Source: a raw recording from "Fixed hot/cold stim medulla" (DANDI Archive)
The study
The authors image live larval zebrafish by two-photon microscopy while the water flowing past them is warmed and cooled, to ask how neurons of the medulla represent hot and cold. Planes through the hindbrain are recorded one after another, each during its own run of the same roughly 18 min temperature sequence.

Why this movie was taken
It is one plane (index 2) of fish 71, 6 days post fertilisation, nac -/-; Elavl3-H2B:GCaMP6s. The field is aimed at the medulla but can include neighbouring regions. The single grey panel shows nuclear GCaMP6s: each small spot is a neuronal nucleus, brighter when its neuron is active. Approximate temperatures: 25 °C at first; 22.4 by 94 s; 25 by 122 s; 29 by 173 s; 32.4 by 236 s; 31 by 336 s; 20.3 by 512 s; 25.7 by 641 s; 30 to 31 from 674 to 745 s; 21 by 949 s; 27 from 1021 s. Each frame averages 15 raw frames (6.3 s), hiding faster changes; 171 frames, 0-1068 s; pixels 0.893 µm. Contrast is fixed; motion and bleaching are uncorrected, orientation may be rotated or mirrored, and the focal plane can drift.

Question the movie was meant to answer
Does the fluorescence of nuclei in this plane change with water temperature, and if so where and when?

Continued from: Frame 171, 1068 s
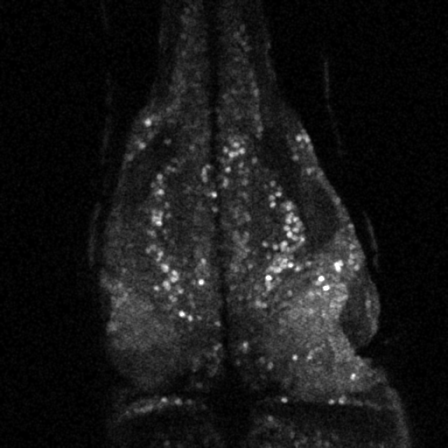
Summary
In larval zebrafish, other work shows that somatosensory neurons carry water temperature to the hindbrain, which helps set swimming. Here nuclear GCaMP6s reports slow changes in neuronal calcium. The dense lateral cells, probably cerebellar granule cells, rose in all three coolings: about 25% by 88 s, 40 to 45% by 433-446 s and 30 to 40% by 917-974 s. Each rise was bilateral and ended when the water rewarmed.

Medullary neurons lining the neuropil on the brighter side were bright in both hot periods (170-258 s and 672-741 s), dim at 22 to 24 °C (528-559 s and 1005 s) and intermediate near 27 °C. A caudolateral cluster and nuclei in the caudal medulla were brightest around the start of each long cooling and faded in colder water.

Much of the rostral medulla lit up together at 584-597 s and decayed by 609 s, in water near 25 °C. The brain also moved repeatedly through the focal plane, so some apparent recruitments were changes in which cells were sampled.

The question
The movie answers this largely yes for one population and probably for others. The granule-like cells brighten with cooling: at similar depths they are clearly brighter below 23 °C than above 26 °C, and low temperature together with cooling rate accounts for most of their variation. The same rise appears in another plane of this fish and in a second fish. Swimming provoked by cold remains an alternative.

The neuropil-lining ring and cluster probably brighten with heat, because the same recognisable nuclei can be compared at 207, 540, 691 and 1005 s. A comparable row in the second fish shows no clear effect. The caudolateral and caudal medullary groups brighten at about 346-415 s and 754-840 s, and at similar times in another plane of this fish. Drift is a serious confound because the brain's outline shifts with the rate of temperature change, so depth is not independent of the stimulus.

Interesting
1. The granule-like cells stayed active in steady 21 °C water (949-974 s), yet dimmed when rewarming began (from 512 s and about 980 s) while the water was still within about 1 °C of its minimum. They may combine low temperature with its direction of change, or follow cold-evoked swimming. Confidence is high for the link to cooling and low for its cause. Tail recording and varied cooling rates would test it.

2. The medullary burst at 584-603 s spared the granule cells and decayed nucleus by nucleus. A similar burst occurred in another plane of this fish at about 967-993 s, in the cold, so it is not tied to one temperature; a struggle or arousal event is likely. Confidence is moderate to high that it was activity, low on the trigger. Simultaneous tail recording would decide.

3. In the caudolateral cluster most nuclei faded in the cold while two neighbours stayed bright, which argues against simple loss of focus. The fading cells could signal cooling from warm water or a slow after-effect of heat. Confidence is low to moderate. Cooling from different starting temperatures with a red nuclear reference for depth would separate these.

